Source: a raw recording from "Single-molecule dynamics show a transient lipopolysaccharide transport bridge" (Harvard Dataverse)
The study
The authors film single dye-labelled subunits (LptA, B, C, D or E) of the machine that carries lipopolysaccharide from the inner to the outer membrane, in bacteria inferred to be live Escherichia coli, to follow how each subunit behaves.

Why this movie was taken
It is one of many recordings made to track individual molecules; this one is of LptA, the periplasmic subunit, in untreated cells. The file name suggests exponential growth and strain LT23 (unconfirmed); the tag and dye are unknown. Yellow to white is LptA by TIRF, which lights only the side of each cell next to the coverslip. Blue is one inverted phase-contrast still taken about 20 s earlier and repeated in every frame, so it cannot show change and may be offset. 150 frames, 0.10 s apart, 0 to 15.2 s of a 41 s recording; no stimulus. The 30.7 µm crop was chosen for being spot-rich (0.080 µm per pixel), lightly smoothed, with fixed contrast; the brightest objects saturate. No bleach or drift correction. Spots can vanish by bleaching, blinking or leaving the lit zone, and some may be dye on the glass.

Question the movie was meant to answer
Where do labelled LptA spots lie relative to the cells, and how do their position and brightness behave over time?

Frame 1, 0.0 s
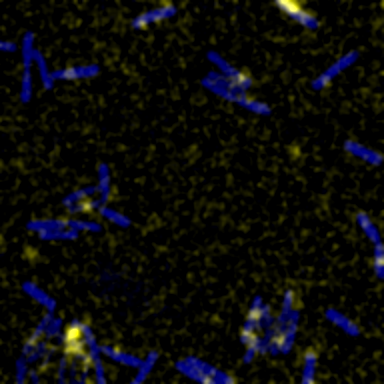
The cells, inferred to be *E. coli*, must keep moving lipopolysaccharide (LPS) from the inner membrane, where it is made, to the outer leaflet of the outer membrane. From other work, the ATPase LptB, with LptF and LptG, extracts LPS and passes it to LptC. LptA, a soluble periplasmic protein, then joins LptC to LptD/E in the outer membrane, forming a bridge along which LPS slides. An LptA built into a bridge should move little, because both ends are membrane-anchored, whereas free LptA should diffuse fast enough to smear within a 0.1 s frame. Following single molecules therefore probes how long LptA stays in a bridge.

At the start, labelled LptA is sparse: many rods show little or no signal, while others carry one or a few compact spots, along the flank or near an end, as in the clustered cells. Such compactness would suit slow, bridge-bound LptA, but one frame cannot establish mobility. The saturated signal on one rod and within a crowded group is too bright for one dye beside the other spots, so it probably reflects many labels, an aggregate or a damaged cell. Faint spots away from any rod are probably dye on glass, and the earlier cell still makes edge placements uncertain.

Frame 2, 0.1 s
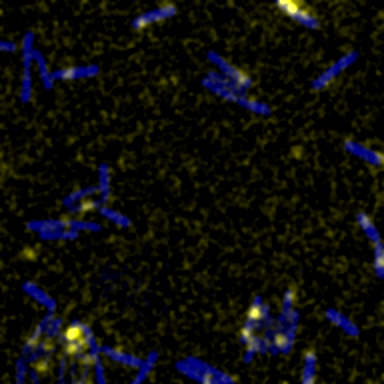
Most of the compact LptA spots hold their positions across this first 0.1 s step: the spot partway along the rod near the bent pair, those in the crowded group and the one in the small open cluster stay within roughly 0.2 µm. A freely diffusing periplasmic protein of LptA's size, if it moves at an assumed 1-3 µm²/s, would typically travel 0.6-1 µm in this time. The persistent spots are therefore moving more slowly than that, as expected if LptA is held in a bridge, although two frames cannot measure dwell time. Faint off-cell spots also persist, so stillness alone does not separate bound LptA from stuck dye.

The largest change is in the ring-shaped cluster, where one LptA spot on the upper flank roughly doubles in brightness without shifting; a weaker spot in the crowded group also brightens. This is probably dye fluctuation, less motion blur, or a second label passing within the same blur, rather than assembly of a new bridge; a single step cannot distinguish these.

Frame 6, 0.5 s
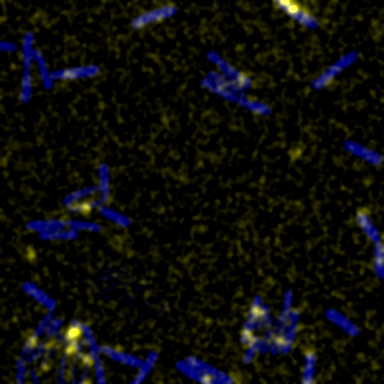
Several LptA spots outlast this 0.4 s interval in place: those in the three-rod cluster, in the crowded group and on the ring-shaped cluster's lower flank stay within roughly 0.2-0.3 µm. Free LptA at the assumed diffusion rate would wander over 1 µm in that time, unless the narrow rod confined it, so slow, probably bridge-held LptA remains the better reading for these on-cell spots.

Other LptA signals are shorter-lived. The spot at the tip of one rod in the ring-shaped cluster lasts through 0.3 s and is gone at 0.4 s, with no clear spot appearing nearby. Such an abrupt loss suits dye bleaching or blinking, or LptA released and blurred by fast diffusion; these look alike here, so the loss does not time a bridge's breakup. A rod elsewhere brightens at one end at 0.2-0.3 s, then shows only weak signal along its length by 0.5 s, possibly mobile LptA. The ring's brightest spot dims and broadens only in the last frame, too briefly to interpret.

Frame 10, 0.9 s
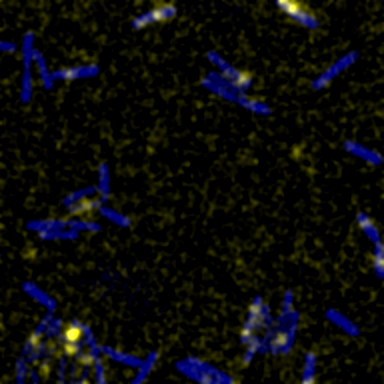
Labelled LptA appears to be in at least two mobility states. In a rod lying alone, about 8 µm from the saturated cell, LptA signal is spread along the length at 0.5 s. By 0.7 s a compact mid-cell focus stands out, and it holds its site through 0.9 s while weaker signal remains along the rod and near the pole far from the saturated cell. Capture of a diffusing molecule by a bridge would fit, but so would a label recovering from a dark state, and the surviving polar signal suggests more than one label in this cell.

Elsewhere LptA stays put. The spot on the rod near the bent pair dips at 0.4 and 0.6 s without leaving its site, so fading alone need not mean a bridge came apart. In the ring-shaped cluster, the lower-flank spot holds its place, and the brightest one persists but dims, so its broadening at 0.5 s did not mark its loss. In the small open cluster, LptA weakens and blurs, regains a focus at 0.8 s, and blurs again, fitting blinking or local motion rather than clear release.

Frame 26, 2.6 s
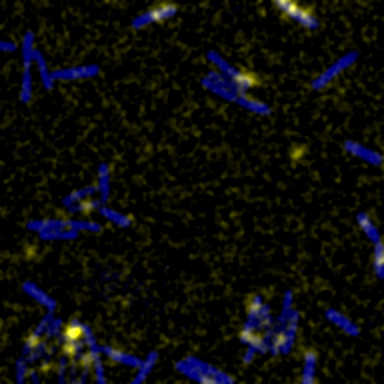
Some LptA stays at one site for about two seconds or more, long enough to suit molecules held in bridges. On the lone rod, the mid-cell focus keeps its place through 2.6 s with a scatter below 0.1 µm, no more than spots on the glass show, while weaker signal spreads along the rod: a bound molecule plus mobile ones would fit. Signal near the far pole disappears at about 1.4 s without disturbing that focus, so it probably came from a separate label.

The LptA spot on the rod near the bent pair keeps its brightness through 2.4 s and is lost within a single 0.1 s frame. One dye bleaching or blinking would drop like this, and so would one LptA released to diffuse. Near the crowded group, LptA makes brief foci at 1.2 and 2.0 s at nearly the same place, possibly short binding or blinking. In the three-rod cluster, LptA fluctuates and then extends sideways from 2.5 s, perhaps as a second molecule arrives.

An off-cell spot fluctuates just as much, so brightness changes alone cannot report bridge assembly or breakup.

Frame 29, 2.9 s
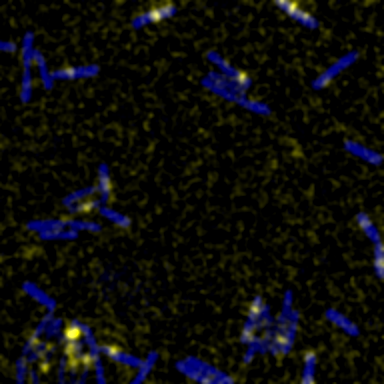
The three-rod cluster probably held two LptA labels, one of which stopped contributing. The signal that had extended sideways stays broad through 2.7 s, is still lopsided at 2.8 s, and by 2.9 s is a single compact spot on the rod. Whatever produced the outer part has bleached, blinked or left. Since that part lay about 0.2 µm beyond the rod's outline, it may instead have been dye on the glass or the result of a small image offset. The remaining spot still suits LptA held in a bridge.

On the rod adjoining the crowded group, LptA gathers into a focus near one end at 2.8 s and is brighter at 2.9 s. Capture of a mobile molecule or recovery from blinking would both fit. Meanwhile the ring-shaped cluster's lower-flank LptA dims briefly while its neighbours persist, and the lone rod's mid-cell focus stays put. An isolated off-cell spot is weaker at 2.9 s, but only within its usual scatter, so single-frame dips should not be read as release in cells either.

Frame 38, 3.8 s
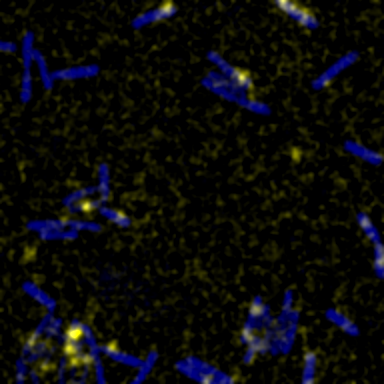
The lone rod carries at least two LptA labels. Its mid-cell focus holds through 3.6 s and is lost by 3.8 s, while a second focus near the pole facing the saturated cell, about 1 µm away, is already visible at 3.3-3.6 s and is the only one left at 3.8 s. Because the two overlap in time, the change is not simply one molecule hopping between sites; release, bleaching or blinking could have ended the mid-cell stay.

The rod near the bent pair carries LptA again at 2.9 s, so its loss at 2.5 s was not final. That signal sits nearer the bent pair at 3.2 s and is gone at 3.3 s, as for mobile LptA, though bleaching could end it. The saturated cell loses its brightest focus by about 3.0 s.

Elsewhere, LptA on the rod adjoining the crowded group shifts about 0.2 µm at 3.3 s and then stays, and the three-rod and small open clusters keep their sites while fluctuating, which suits bridge-held molecules. However, an off-cell spot is equally stationary. One spot in the ring-shaped cluster vanishes at 3.1 s, and a focus on a rod of the open cluster at 3.8 s is too new to interpret.

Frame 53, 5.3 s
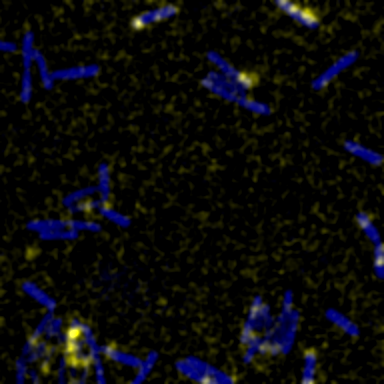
LptA on the lone rod appears at a new site. The focus near the pole facing the saturated cell is gone by 4.0 s, the rod carries little concentrated signal through 4.8 s, and a focus then emerges at the far pole at 4.9-5.1 s, about 2.6 µm away, and strengthens by 5.3 s. Release, fast diffusion and recapture would fit easily in that gap, but so would one label going dark and another being caught or recovering from a blink. In the saturated cell, new foci likewise light up farther along the rod at 4.2 and 5.3 s, without any visible travel from the earlier one.

In the three-rod cluster, LptA stays about half again brighter through 4.4 s, then falls back within one frame and persists at the same site, as if a second label there had stopped contributing. The sideways extension returns at 5.3 s; its earlier loss was therefore probably not bleaching, if the same label returned.

The open cluster's new focus at 3.8 s lasted a single frame. An off-cell spot stays lit through 4.4 s and disappears in one frame, confirming that abrupt losses need no bridge breakup.

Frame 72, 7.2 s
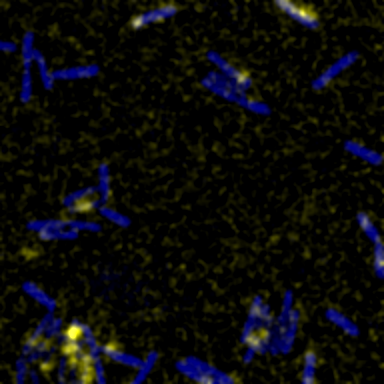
LptA on the lone rod now stays in one place for longer. The focus that formed at the far pole holds there through 7.2 s, about two seconds, as expected if a molecule is captured in a bridge. A second signal brightens at the opposite pole around 6.9 s and fades by 7.2 s while the first remains, further evidence that this rod carries at least two labels.

In the stacked rods below the small open cluster, a new LptA focus switches on near one end at 6.2-6.3 s and keeps both its site and its brightness through 7.2 s. Capture of a mobile molecule would fit, as would recovery from a dark state. The three-rod cluster has lost its sideways extension again by 5.6 s, yet its on-rod LptA persists, so the two behave as separate emitters. A weaker focus also holds at the cluster's opposite side until about 6.9 s.

The ring-shaped cluster's LptA is less settled: a focus on its lower flank at 6.3-6.5 s is gone by 6.7 s, from brief binding or blinking.

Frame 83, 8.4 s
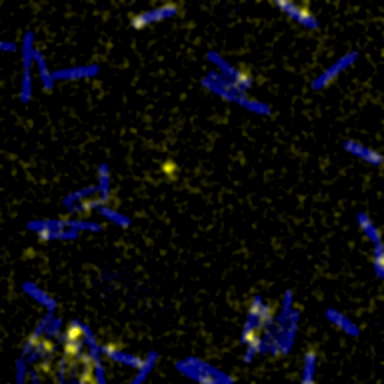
A labelled particle has probably just settled on the glass, well away from any cell: an off-cell spot is absent at 7.9 s, barely present at 8.0 s and fully bright at 8.1 s, and it keeps its place through 8.4 s. Free dye, shed labelled LptA or debris arriving from the medium would all fit, as would adsorbed dye leaving a dark state. Since no LPS bridge is expected there, sudden arrest or brightening cannot by itself identify capture in a bridge.

Longer stays within cells remain more informative. On the lone rod, LptA keeps its polar site for over three seconds in all, and the stacked rods, the three-rod cluster and the rod adjoining the crowded group keep theirs while fluctuating, consistent with bridge-held molecules. That adjoining rod gains a second LptA focus at its other end from about 7.8 s, by capture or recovery from blinking. The saturated cell's bright focus weakens at about 7.5 s but stays visible, probably as one or more of its many labels go dark.

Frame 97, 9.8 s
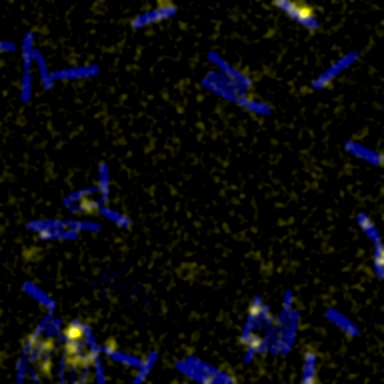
Two of the longest-lived LptA foci are lost, but the cause remains open. In the three-rod cluster, LptA flares at 9.1 s and is still a compact focus at 9.4 s; it then spreads faintly along the rod's flank at 9.5-9.7 s and is nearly gone by 9.8 s, after more than nine seconds at this site. The brief spreading would suit LptA coming loose and moving before it left, although two labels going dark in turn could look similar. On the lone rod, the polar LptA holds through 9.6 s and vanishes within one frame, ending a stay of about 4.7 s; release, bleaching and blinking all fit.

A weaker focus on the flank of the stacked rods is lost by 8.7 s. The off-cell particle stays bright through 8.9 s and is gone at 9.0 s, so bleaching or detachment can mimic release.

The saturated cell's focus, dim until 8.7 s, recovers by 9.1 s. Bleaching alone therefore cannot explain its earlier dimming; blinking, new labels or movement within the lit zone probably contribute. The ring-shaped cluster still shows LptA at two flank sites, though fluctuating.

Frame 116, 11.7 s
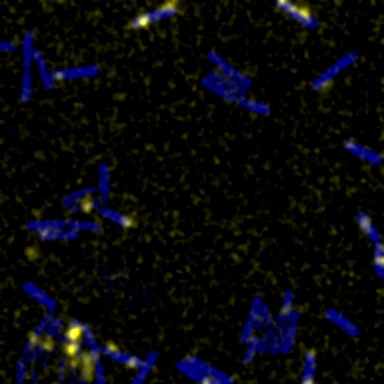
LptA appears to gain and lose sites within cells on a timescale of seconds. The lone rod regains LptA at the far pole, where its long-lived focus had been lost about a second before: brief flashes at 10.7 and 11.1 s are followed by a bright focus from 11.3 s, which loses intensity at about 11.7 s. Repeated capture near one site would fit, as would one label blinking. The rod near the bent pair regains LptA at 10.2 s; it settles about 0.35 µm nearer the adjoining end by 10.7 s and stays for a second. On the rod adjoining the crowded group, the focus at the other end is replaced at about 10.3 s by one about 0.8 µm inward.

The ring-shaped cluster's two flank foci hold through 10.4 s, then weaken sharply by 10.8 s. Near-coincident loss at two sites needs no shared biological cause; bleaching, release or a focus change could contribute.

LptA recurs at two edges of the three-rod cluster from about 10 to 11 s, one of them about 0.35 µm from the lost focus, before fading. The open cluster's focus persists, while its new polar signal at 11.6-11.7 s is too recent to interpret.

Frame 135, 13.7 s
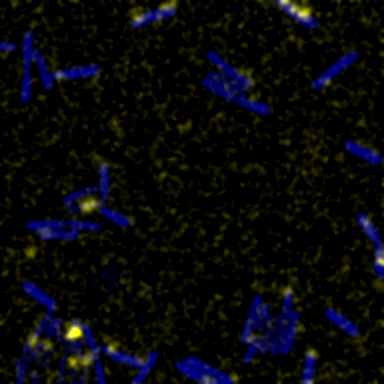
LptA stays differ widely in length between cells, as expected if some molecules are held in bridges while others bind briefly. The open cluster's polar LptA, new at 11.6 s, holds its site through 12.5 s and is gone at 12.6 s without returning by 13.7 s, a visit of about one second. By contrast, the rod near the bent pair keeps LptA at the same end, now for over three seconds, the stacked rods have kept theirs for over seven, and the open cluster's other focus also persists, fluctuating.

In the crowded group, the lower of two very bright foci lasts through 12.6 s and is gone one frame later, while its neighbour stays bright. Such a selective loss argues against a general focus change; one bright emitter bleaching or blinking, or a cluster leaving as a unit, would fit.

On the lone rod, LptA sits about 0.4 µm inward of the far pole's tip until 12.6 s, then recurs closer to the tip, brightest at 13.1 s; neighbouring sites or two labels would explain this. In the ring-shaped cluster, LptA reappears on the lower flank at 13.0-13.4 s and at one rod's tip from 13.2 s, so its earlier losses there were not final.

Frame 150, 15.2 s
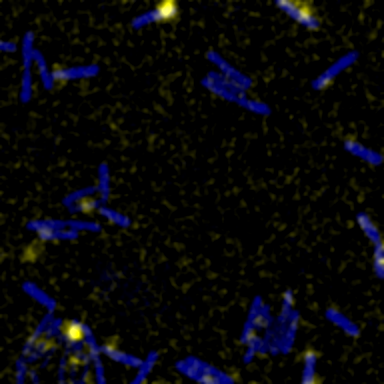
The lone rod gains far more signal than one captured LptA would explain. Its far pole fades by about 14.0 s, and a near-saturating focus switches on at 14.2 s at the pole nearer the saturated cell, roughly 2.7 µm away. That focus holds through 14.9 s, dims at 15.0 s, and is replaced at 15.1-15.2 s by a broader, saturated signal centred about 0.3 µm away and overhanging the rod. One dye should not behave like this, so several labels, an aggregate or a labelled particle arriving at the pole seem more likely than ordinary bridge assembly.

Brief stays continue elsewhere. The three-rod cluster shows LptA at two places at 14.5 s, mainly one at 14.7 s, and almost none by 15.2 s, suiting short binding or blinking. The rod near the bent pair still carries LptA, fainter, at the same end after about five seconds, the stacked rods keep theirs after nine and the rod adjoining the crowded group after twelve, while off-cell signal beside the stacked rods persists too. Long and short stays thus coexist, but bridge dwell times remain unresolved because label loss and release look alike.

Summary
LptA is the soluble periplasmic link that, from other work, joins LptC in the inner membrane to LptD/E in the outer membrane, so that LPS can cross between them [PMC8727689]. LptA held in such a bridge should stay nearly still, because outer-membrane proteins are reported to be immobile [PMC11912417], while free LptA should blur within 0.1 s.

The cells showed compact, stationary LptA as well as weaker, spread signal. In the small open cluster, LptA kept one fluctuating site from 0 to 15.2 s. The rod adjoining the crowded group kept one for twelve seconds from 3.3 s and the stacked rods one for nine from 6.3 s, while the three-rod cluster lost its site by 9.8 s after more than nine. The lone rod showed foci at mid-cell (0.7-3.6 s), near one pole (3.3-3.9 s) and at the far pole (5.0-9.6 s, and again nearby from 11.3 to 13.9 s); some overlapped in time, so several labels were present. Shorter visits included a polar focus lasting about one second from 11.6 s. Capture and release by bridges would explain this mixture, but blinking, bleaching and overlapping labels would too. The lone rod's saturated pole at 15.2 s probably reflects many labels or a particle.

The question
The movie answers this partly. Compact LptA spots overlie rods, along flanks and at poles, while other rods carry little signal; the 0.0, 5.3 and 15.2 s frames show this. Per unit area, spots lasting over 2 s were about 40 times commoner on cells than off, so chance dye on the glass explains few of them; a second LptA recording gave a similar excess. The 20 s older outline leaves edge placements uncertain, including the three-rod extension at 5.3 s. Many long-lived foci scatter by only 0.04-0.08 µm and drift by 0.1 µm or less over seconds, as still as spots on the glass. Others vanish, often within one frame (2.5, 9.7 and 12.7 s), return or appear elsewhere. Off-cell spots also fluctuate, and one vanishes in one frame at 4.5 s, yet another stays lit through 15.2 s. The movie therefore shows long and short stays, but not bridge binding or its lifetime; LptA docked only to LptD/E should look just as still.

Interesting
1. LptA returns at or near former sites after dark gaps, as on the rod near the bent pair (2.5-2.8 s), the lone rod's far pole (9.7-10.6 s) and the ring-shaped cluster's lower flank (about 11-12.5 s). Blinking is likeliest; long-lived docking sites are possible. Confidence is moderate for recurrence, low for cause. Fixed cells would measure blinking, and co-imaging LptD would test docking.

2. In the saturated cell, the brightest signal lies about 1.3 µm farther along the rod at 5.3 s than at 0.0 s. The first focus is lost by 3.0 s and others light up in place at 4.2 and 5.3 s, which argues against one aggregate drifting; separate clusters of labels switching on and off, perhaps in a damaged cell, fit better. The change of site is clear, its cause uncertain. A viability dye and faster tracking would help.

3. The lone rod's pole carries weak signal throughout, gains a near-saturating focus from 14.2 to 14.9 s, dims at 15.0 s, and then shows a broader, brighter one about 0.3 µm away. This could be a particle on the glass or local LptA accumulation; I slightly favour the particle. Simultaneous phase imaging, washing and a dye-only control could separate them.

